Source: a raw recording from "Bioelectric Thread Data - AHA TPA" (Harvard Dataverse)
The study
Fibrin threads seeded with human iPSC-derived cardiomyocytes (WTC-GCaMP6f) are meant to carry excitation between pieces of heart tissue. Here one healthy, isolated, perfused rat heart received three sutures in turn.

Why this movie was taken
It is one of repeated, non-independent trials testing delivery by suturing; this one is suture 3, paced at 2 Hz. Others with suture 3 are unpaced or paced at other rates. The view is the left ventricle. Left: raw fluorescence, grey (inferred green camera). Right: dF/F, 0-27.3%, square-root scale, black-purple-orange-pale yellow, against a running 4 s resting baseline, lightly smoothed, damped in dim areas. The channel mixes GCaMP6f calcium (human cells only) with a weak rat di-4-ANEPPS voltage signal (1-2%, brighter on depolarisation). Recorded trigger: 33 pulses, first at 0.07 s, then every 0.500 s; a stimulus does not imply a response. Electrode site is not recorded (probably the suture), nor is any contraction blocker. Each frame averages 30 ms; 0-16.38 s. About 33 µm per pixel before 3x enlargement. Motion is uncorrected: edge flicker and texture can be movement, and glow beside tissue scattered light. No structures are labelled.

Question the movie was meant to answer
Does fluorescence change during 2 Hz pacing, where, and with what timing relative to the stimuli?

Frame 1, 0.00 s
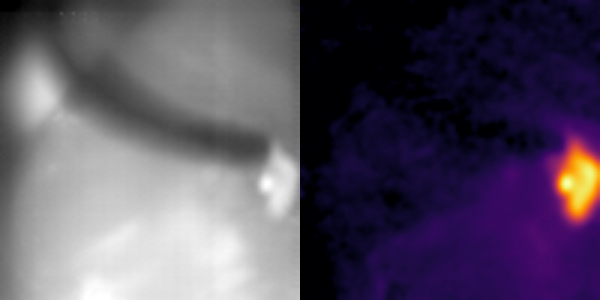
The human cardiomyocytes are already loaded with calcium as the recording opens: a compact patch at the edge of the field, bright in raw fluorescence, sits near the top of the dF/F scale, far above the 1-2% expected from rat di-4-ANEPPS. This is therefore almost certainly GCaMP6f, marking the patch as probably an exposed part of the seeded suture. Because the first recorded pulse comes at 0.07 s, that pulse cannot have caused this rise. A response to pacing begun before the recording is likeliest, since the 1.5 Hz recording of the same suture also opens with a transient that starts before its first logged pulse; a spontaneous beat remains possible. One frame cannot say whether calcium is rising or falling.

The host is a perfused rat left ventricle, whose myocytes normally pass action potentials through gap junctions, each triggering calcium release and contraction. The human cells cycle calcium similarly, but typically more slowly, since iPSC-derived cells are immature. The faint glow in nearby myocardium may be scattered GCaMP light or weak rat voltage signal. The dark curved band ending bluntly against the patch is probably the stimulating electrode: it is present in paced recordings of this suture and absent from an unpaced one. The bright patch near its other end is separate, since it is there without the band; it shows no comparable signal and stays unidentified.

Pacing at 2 Hz will test whether the human cells follow each stimulus. Following would show excitability, but not by itself coupling to rat muscle.

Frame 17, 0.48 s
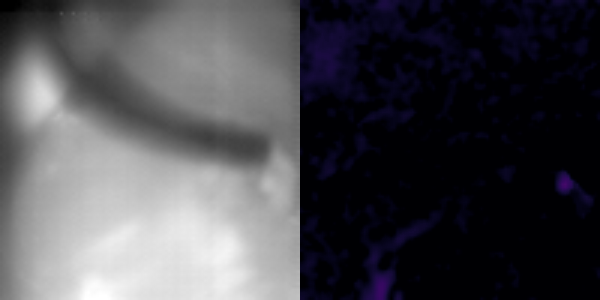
The human cardiomyocytes are relaxing: GCaMP6f in the patch falls steadily from its opening high, in raw fluorescence as well as dF/F, to near rest by 0.48 s. The first frame therefore caught the transient near its peak or already falling. SERCA and sodium-calcium exchange are probably clearing the calcium, with indicator unbinding slowing the apparent decay. The small round spot, the strongest at the start, is the last to fade. The 0.07 s pulse produces no fresh rise, perhaps because it reached cells still refractory, or failed to capture.

The rat ventricle keeps different time. Its broad, faint signal is gone by 0.09 s, returns at 0.33 s, and is gone again by 0.39 s. Returning while the patch is dim, it cannot be mainly scattered GCaMP light, as I earlier allowed; di-4-ANEPPS reporting brief depolarisations fits better, though motion or illumination flicker remains possible. If so, this beat, 0.26 s after the pulse, is probably intrinsic, and the human cells did not visibly respond to it.

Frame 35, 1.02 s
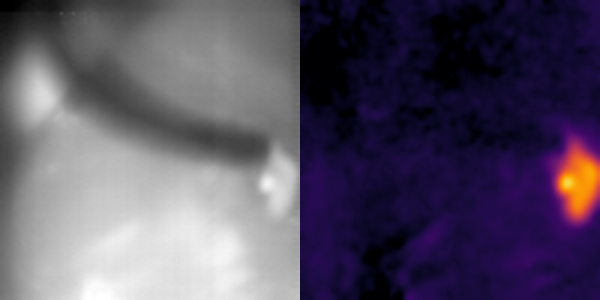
The human cardiomyocytes fire a new calcium transient: GCaMP6f is at rest at 0.57 s, starts to rise by 0.63 s at the end of the patch touching the probable electrode, fills the rest by 0.75 s, peaks near 0.84 s and is declining at 1.02 s. The round spot peaks later, around 0.93 s, matching its late fading before. Excitation probably starts at that first end. The spot lies only about 0.3 mm away yet reaches half its rise about 0.1 s later, roughly 0.3 cm/s if the route is straight. Human cardiomyocytes on fibrin microthreads conducted at about 4-24 cm/s [PMC6004416], so weak coupling, an indirect path or slower calcium handling in the spot is likelier than ordinary conduction.

The rise begins about 0.07 s after the 0.57 s pulse. The rat ventricle brightens broadly at 0.66 s, sparing the still-resting part of the graft, and is dim by 0.75 s; because the graft starts one frame before this beat, the beat cannot have triggered it. With beats near 0.33, 0.66 and 1.0 s, the rat muscle seems to keep its own roughly 3 Hz rhythm, not the 2 Hz pacing. Pulse capture is therefore likely, although one transient cannot exclude spontaneous firing. The glow beside the graft at its peak is probably scattered GCaMP light.

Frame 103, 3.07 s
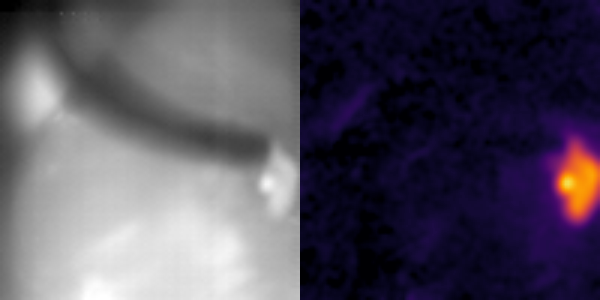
The human cardiomyocytes now look driven by the pacing, but they miss some pulses. GCaMP6f is near peak at 1.35 and 2.37 s, about 0.3 s after the 1.07 and 2.07 s pulses, as after the 0.57 s pulse. At 2.74 s, 0.17 s after another pulse, it is again brightest at the first-firing end, with the round spot lagging; by 3.07 s the spot leads the decline. The repeated sequence suggests one excitation route through the graft.

The 1.57 s pulse fails: calcium is low and late-phase at 1.71 s and fully cleared by 2.04 s. With the missed 0.07 s pulse, this suggests two responses per three stimuli. Incomplete recovery of excitability in slowly repolarising, immature cells is a likely cause, and the pause then restores it.

The timing points to pulse capture. Each rise starts about 0.07-0.11 s after its pulse, the second of a pair about 0.03-0.05 s later than the first, whereas the interval from the preceding rat beat ranges from about 0.02 to 0.3 s. The rat ventricle keeps flashing every 0.33 s throughout, and its 1.98 s beat meets rested human cells that stay quiet until the next pulse, so a rat-mediated route is unlikely.

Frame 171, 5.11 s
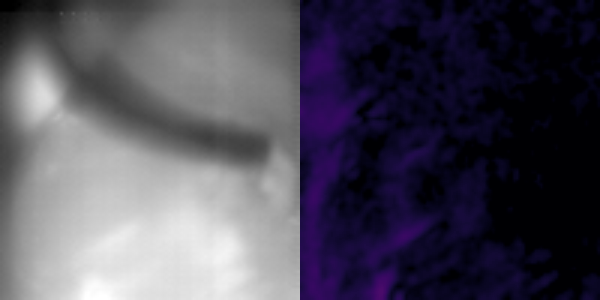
The human cardiomyocytes keep answering two stimuli and missing the third, which supports the earlier reading of 3:2 capture. GCaMP6f is nearly cleared at 3.40 s, when a response to the 3.07 s pulse would be near its peak. The 3.57 s pulse works: by 3.76 s calcium is highest at the first-firing end while the round spot lags. The 4.07 s pulse also works, with calcium strong again at 4.42 s. The 4.57 s pulse fails, as calcium is only decaying at 4.78 s and is at rest by 5.11 s.

The missed 3.07 s pulse meets higher calcium than the captured 4.07 s pulse (seen at 4.09 s), though both follow a captured pulse by about 0.5 s. The second response of each pair therefore probably starts later or lasts longer, leaving the next pulse to meet refractory cells. This resembles Wenckebach block.

The rat ventricle's far margin brightens slowly along tissue texture, suggesting movement or drift rather than a beat.

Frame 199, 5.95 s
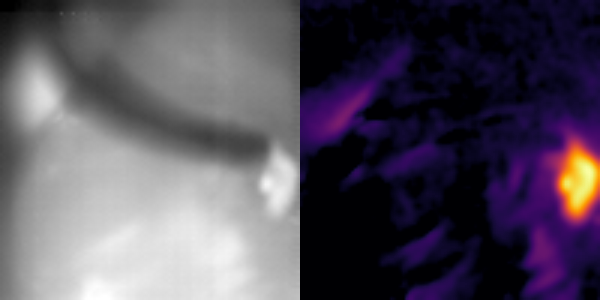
The human cardiomyocytes follow two successive pulses, as the 3:2 capture pattern predicted. After the missed 4.57 s pulse they start from rest. By 5.26 s, 0.19 s after the next pulse, GCaMP6f is strongest at the first-firing end, and by 5.38 s the round spot has joined. The spot then leads the decline at 5.53 s. By 5.68 s, 0.11 s after the following pulse, that first end is already brighter than the rest, which is still relaxing, and calcium is near peak throughout at 5.95 s.

The second transient thus starts before calcium from the first is cleared, as uptake and extrusion are probably too slow for 0.5 s intervals. It is also later: the first end reaches half its rise about 0.02 s, and the round spot about 0.04 s, behind their timing in the first beat. Activation is therefore probably slowed in incompletely recovered cells, as Wenckebach-like block requires, although both lags are close to one frame.

The rat myocardium's texture-aligned streaks fade at 5.38 and 5.80 s while the graft is bright, so they are probably contraction movement rather than scattered GCaMP light. The roughly 0.5 s between graft responses matches the pacing better than a 3 Hz rat rhythm, weakening the rat-mediated route.

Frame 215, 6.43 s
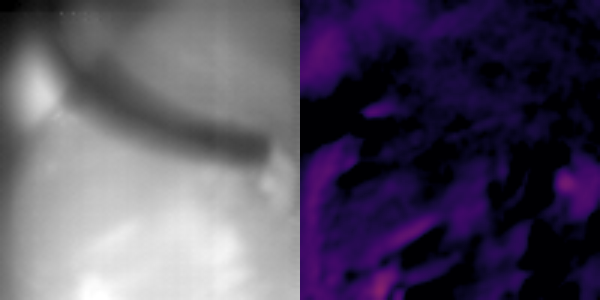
The human cardiomyocytes only relax, so the 6.07 s pulse fails, as the 3:2 pattern predicted. GCaMP6f falls without interruption from its 5.95 s peak to near rest at 6.43 s. The first-firing end shows no new rise at 6.19 or 6.28 s, when it was already brightening after captured pulses. The pulse met cells still heavily loaded with calcium; they were probably also refractory, though GCaMP does not report membrane voltage. The round spot again stays brightest longest, so its lag is consistent from beat to beat.

The rat ventricle keeps cycling meanwhile. Its faint texture pattern at 5.95 s returns at 6.28 s, and the opposite pattern at 6.10 s returns at 6.43 s. This is probably contraction movement, repeating about every 0.33 s, which supports the early 3 Hz estimate and shows the muscle is not following 2 Hz pacing one-to-one. Graft intervals of about 0.5 s do not fit whole rat cycles, so direct capture of the graft remains likelier than a rat-mediated route.

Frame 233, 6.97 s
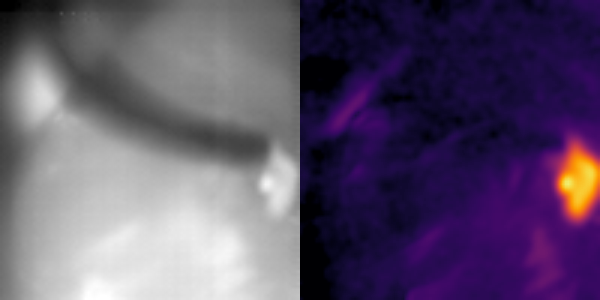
The human cardiomyocytes regain excitability after the missed pulse and answer the 6.57 s stimulus, restarting the 3:2 cycle. GCaMP6f clears, apart from remnants including the round spot at 6.52 s, and is at rest at 6.61 s. Within 0.13 s of the pulse, calcium is rising along the patch, highest at the usual first end. The spot is delayed at 6.79 s, joins the near-maximal signal at 6.88 s, and stays high as the rest declines at 6.97 s. Rapid calcium release followed by slower uptake and extrusion would explain this fast rise and longer decay.

The rat ventricle's texture patterns still alternate about every 0.33 s. At 6.97 s it also brightens broadly while the graft dims, so scattered GCaMP light is not the main cause; a rat depolarisation is plausible. The previous rat beat falls at 6.64 s, in the same frame as the first graft rise. That leaves little time for rat excitation to reach the graft and raise calcium there, and the graft's delay after the pulse, about 0.07 s, is the same as when the rat beat came at other moments. Direct capture therefore remains the better explanation.

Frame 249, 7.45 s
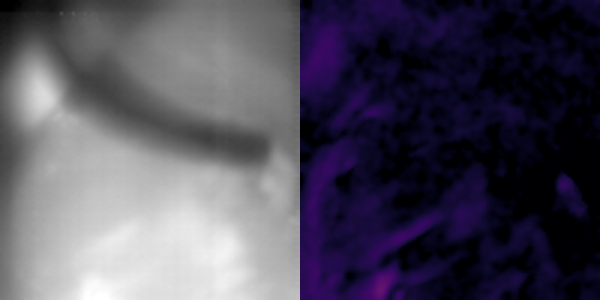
The human cardiomyocytes break the 3:2 pattern: after answering only the 6.57 s pulse, they miss the 7.07 s one that my earlier reading predicted they would follow. GCaMP6f falls without interruption to near rest at 7.45 s, the round spot fading last as before, and the first-firing end shows no new rise at 7.21 or 7.30 s. Calcium at the missed pulse, about 8% dF/F at the first-firing end, is nearly the same as at the captured 5.57 s pulse, so leftover calcium does not explain the failure. Capture at 0.5 s intervals therefore looks marginal, with a small change in membrane recovery or stimulus effectiveness, neither of them reported by GCaMP, perhaps enough to lose a beat.

The rat ventricle repeats a clearer sequence. It brightens broadly at 6.97 and 7.30 s, loses that glow within 0.09 s, then shifts toward its opposite texture pattern. This fits brief depolarisation followed by contraction, about 0.33 s apart. The already dim graft shows no response by 7.45 s to the 7.30 s beat, which weakens, but does not exclude, a rat-mediated route.

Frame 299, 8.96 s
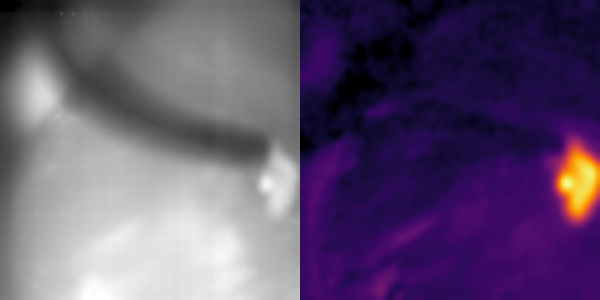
The human cardiomyocytes settle into answering alternate pulses, so 3:2 capture has given way to 2:1, with one calcium transient per second. After the missed 7.07 s pulse, they answer the 7.57 s one: GCaMP6f is rising from the usual first end at 7.69 s, before the round spot, and is near maximal throughout at 7.96 s. The 8.07 s pulse fails, as calcium is falling at 8.21 s, the spot leading, and is at rest by 8.45 s. The 8.57 s pulse repeats the rise and reaches a similar level at 8.96 s. Recovery in the graft has probably become slower or stimulation less effective; a full second lets the cells restore excitability and calcium stores.

The rat ventricle glows broadly at 7.96 and 8.96 s, matching its estimated 0.33 s cycle, though scattered GCaMP light may contribute. Three such cycles nearly equal one graft interval, so spacing alone no longer argues against a rat-mediated route here. Latency still does: each graft rise starts about 0.06 s after its pulse, as when rat beats fell elsewhere, and within about 0.02 s of the nearest rat beat, which is very short for excitation to cross and raise calcium.

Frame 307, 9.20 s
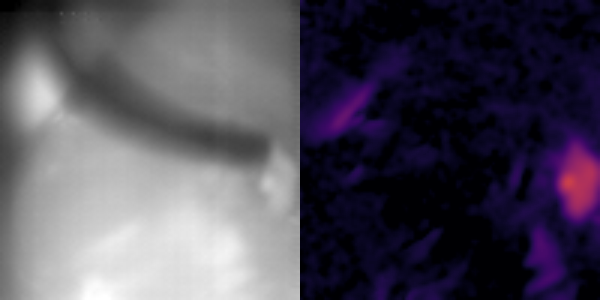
The human cardiomyocytes are clearing calcium and apparently ignore the 9.07 s pulse, as 2:1 following predicts. GCaMP6f falls without interruption from near peak to probably less than half of it by 9.20 s, and the round spot again stays brightest. The first-firing end shows no new rise 0.13 s after the pulse, about when captured pulses have already lifted it. The pulse met calcium-loaded, probably still refractory cells.

The rat ventricle finishes its own beat. Its broad glow drops by 8.99 s and is largely gone by 9.05 s while the graft is still bright, so scattered GCaMP light, which I allowed at 8.96 s, contributes little. A brief di-4-ANEPPS depolarisation fits better. The opposite texture pattern then builds from 9.08 to 9.17 s, as expected if contraction follows excitation, though motion is inferred. No broad glow follows the pulse by 9.20 s, so the rat muscle in view shows no sign of capture either.

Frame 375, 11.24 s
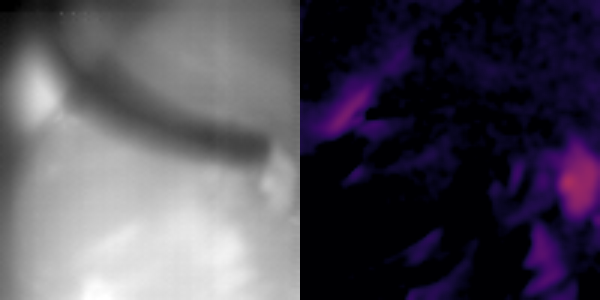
The human cardiomyocytes hold 2:1 following, with one calcium transient per two pulses. GCaMP6f is at rest at 9.53 and 10.55 s, just before the 9.57 and 10.57 s pulses, then near maximal about 0.3 s after each. The 10.07 and 11.07 s pulses apparently fail: by 10.22 and 11.24 s the patch is only decaying, without the first-end rise that marks capture, and the round spot lags as before. A full second probably restores both excitability and releasable calcium, since the two peaks are similarly strong.

The rat ventricle's texture barely changes because these samples fall about 0.34 s apart, close to its estimated cycle. That fits a continuing 3 Hz rhythm but cannot exclude fixed displacement. Samples 1.02 s apart catch the graft slightly dimmer each time (9.20, 10.22, 11.24 s), as expected for a 1.00 s interval sampled progressively later. This weakly favours pacing over every third rat beat, though smaller transients or baseline drift could contribute. Glow beside the graft rises and falls with it, so it is probably scattered GCaMP light.

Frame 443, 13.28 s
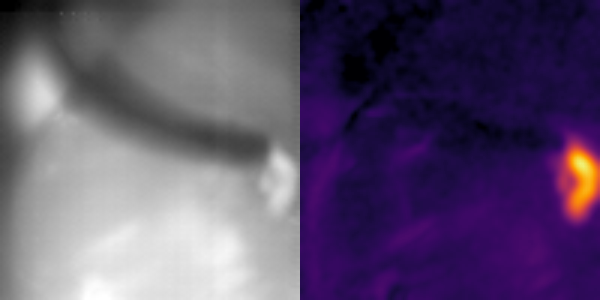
The human cardiomyocytes regain the ability to answer consecutive pulses, so 2:1 following was only a temporary state and 3:2 capture probably returns. From rest at 11.57 s, they answer that moment's pulse, with GCaMP6f high throughout the graft at 11.93 s. By 12.26 s, 0.19 s after the 12.07 s pulse, the usual first-firing end leads while the round spot has dimmed; a simple decay would leave the spot brightest, so this is a second transient. The 12.57 s pulse finds calcium still high and fails, with only the spot's remnant left at 12.95 s. The 13.07 s pulse then restarts the sequence by 13.28 s. Recovery time probably sits close to 0.5 s.

The 0.5 s response spacing again argues against triggering by whole 0.33 s rat cycles. The rat ventricle appears brighter at 11.93, 12.26, 12.59, 12.95 and 13.28 s because each of these moments falls on one of its own beats; between them the glow returns to its dim resting level. At 12.95 s it flashes while the graft rests, so scattered GCaMP light is not the source, and brief di-4-ANEPPS depolarisations on an unchanged 3 Hz rhythm explain it better than a lasting brightening.

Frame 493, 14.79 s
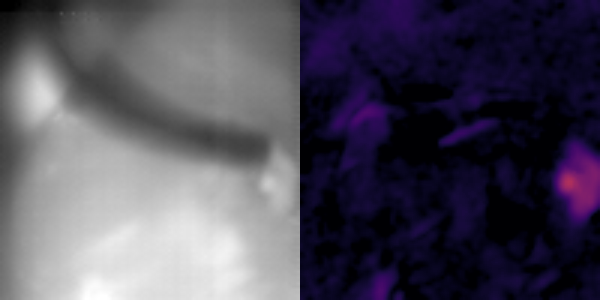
The human cardiomyocytes now answer three pulses in a row before missing one, so capture has improved to 4:3, beyond the 3:2 pattern I expected. About 0.2 s after the 13.07, 13.57 and 14.07 s pulses, GCaMP6f leads at the usual first-firing end while the round spot lags. By 14.79 s, 0.22 s after the 14.57 s pulse, calcium is only draining, with the spot brightest.

Wenckebach-like block gains further support. The three rises begin progressively later after their pulses, at about 0.06, 0.08 and 0.11 s, and the spot's delay grows too, while peak calcium stays the same; the responses are later rather than weaker. Probably each beat starts slightly later in incompletely recovered cells, until a pulse meets refractory tissue and the pause resets them. The steps are shorter than one frame, so the trend is firmer than any single value.

The rat ventricle's broad glow vanishes by 13.52 s and returns at 14.28 s, three estimated rat cycles after 13.28 s. This favours its own beat over baseline drift.

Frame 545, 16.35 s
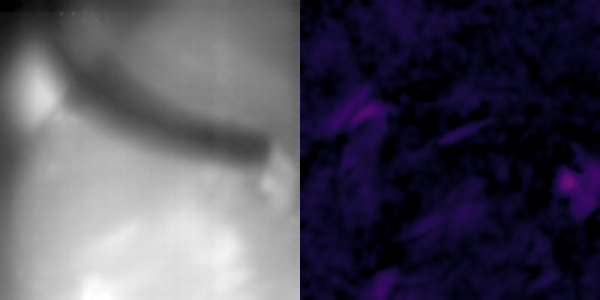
The human cardiomyocytes end the recording back in 3:2 capture, answering the 15.07 and 15.57 s pulses and missing the last, at 16.07 s. From rest at 15.06 s, GCaMP6f is highest at the usual first-firing end by 15.30 s; at 15.84 s that end leads again while the round spot has dimmed. By 16.35 s calcium is nearly cleared.

The second response again seems delayed: it shows the same spread at 0.27 s as the first did at 0.23 s, and more calcium remains half a second after its pulse. Slowed conduction or activation in incompletely recovered cells is likely, leaving the final pulse to meet refractory tissue.

The rat ventricle shows matching texture at 15.06 and 16.08 s, about three of its cycles apart, while the graft is resting, then loaded. Graft activity is therefore not locked to the rat beat. Pacing excites the human cells intermittently, but the movie shows no capture of rat muscle.

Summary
The human cardiomyocytes in the edge patch, probably exposed suture, act as an excitable graft. Each response is a fast GCaMP6f rise, probably calcium release triggered by an action potential, followed by slower clearance. Calcium is already high at 0.00 s, before the first recorded pulse, and that pulse (0.07 s) fails. The opening decay matches those after later second responses, so pacing was probably already running. From 0.57 s the graft answers two pulses in three, including those at 5.07 and 5.57 s but not 6.07 s. It slips to alternate pulses from 6.57 to about 11 s, then recovers through 3:2 and one 4:3 group (13.07-14.57 s) to end in 3:2. Missed pulses find calcium uncleared, but some captured pulses meet almost as much, so incomplete membrane recovery is the likelier cause; voltage was not measured there.

The rat ventricle shows faint brightenings of about 1%, plausibly di-4-ANEPPS depolarisation, followed by texture shifts that suggest contraction. These repeat every 0.33 s throughout, a 3 Hz rhythm that is probably its own: it also persists in an unpaced recording.

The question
The movie largely answers this. Fluorescence clearly changes in the human graft: it is high at 0.00 and 6.97 s, at rest at 5.11 s, decaying at 11.24 s and nearly cleared at 16.35 s. Of 33 pulses, 20 are answered. Captured pulses start a rise after about 0.06-0.11 s, with a peak near 0.3 s (0.57-0.84 s; 6.61-6.88 s). That delay is nearly constant for rested cells, about 0.06-0.08 s, whereas the interval from the preceding rat beat spans almost the whole rat cycle. The graft therefore follows the pacing, not the rat. The rise starts where a dark, blunt-ended band touches the patch. This is probably the electrode, as it is missing from the unpaced recording, so direct stimulation is likely. The rat muscle changes weakly at 3 Hz (6.97, 7.30 s), with beat intervals undisturbed by the pulses, so no capture is visible in either direction between graft and host. Weak or local coupling cannot be excluded. Human patches placed on the rat epicardium were likewise uncoupled at four weeks, while cells injected into the wall did couple [PMC4498815].

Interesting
First, the capture ratio drifts between 3:2, 2:1 and 4:3 at fixed pacing. Second responses begin about 0.02-0.05 s later than first ones, and the three beats of the 4:3 group are progressively later, which fits Wenckebach-like block in cells whose recovery time is close to 0.5 s. At 1.5 Hz the same graft answered 22 of 24 pulses. I am confident of the missed beats and fairly confident of the delay. The rat beat may also tip the balance: second pulses falling 0.25-0.33 s after a rat beat were all answered (4 of 4), but only 3 of 8 falling 0.08-0.15 s after one, during contraction. Movement at the electrode could do this, or chance, given so few beats. Stepping rate and stimulus strength, with contraction blocked and graft voltage mapped, would separate these.

Second, calcium repeatedly rises first beside the probable electrode and last in the round spot, which also fades last. The spot lags by about 0.1 s over only about 0.3 mm, far slower than the 4-24 cm/s reported for human cardiomyocytes on fibrin microthreads [PMC6004416]. The order is clear; its cause is not. It could reflect a poorly coupled or indirect path, or a cell cluster with slow calcium handling. Moving the electrode, faster imaging and histology of the spot would distinguish these.

Third, the bright patch near the band's other end never shows a graft-like transient. It changes by about 1% or less, mainly at the rat's rate and with slow drift, and it is present even without the band, so it is not part of it. It may be heart tissue or unseeded material; I have low confidence in its identity. Human-specific staining would test this.

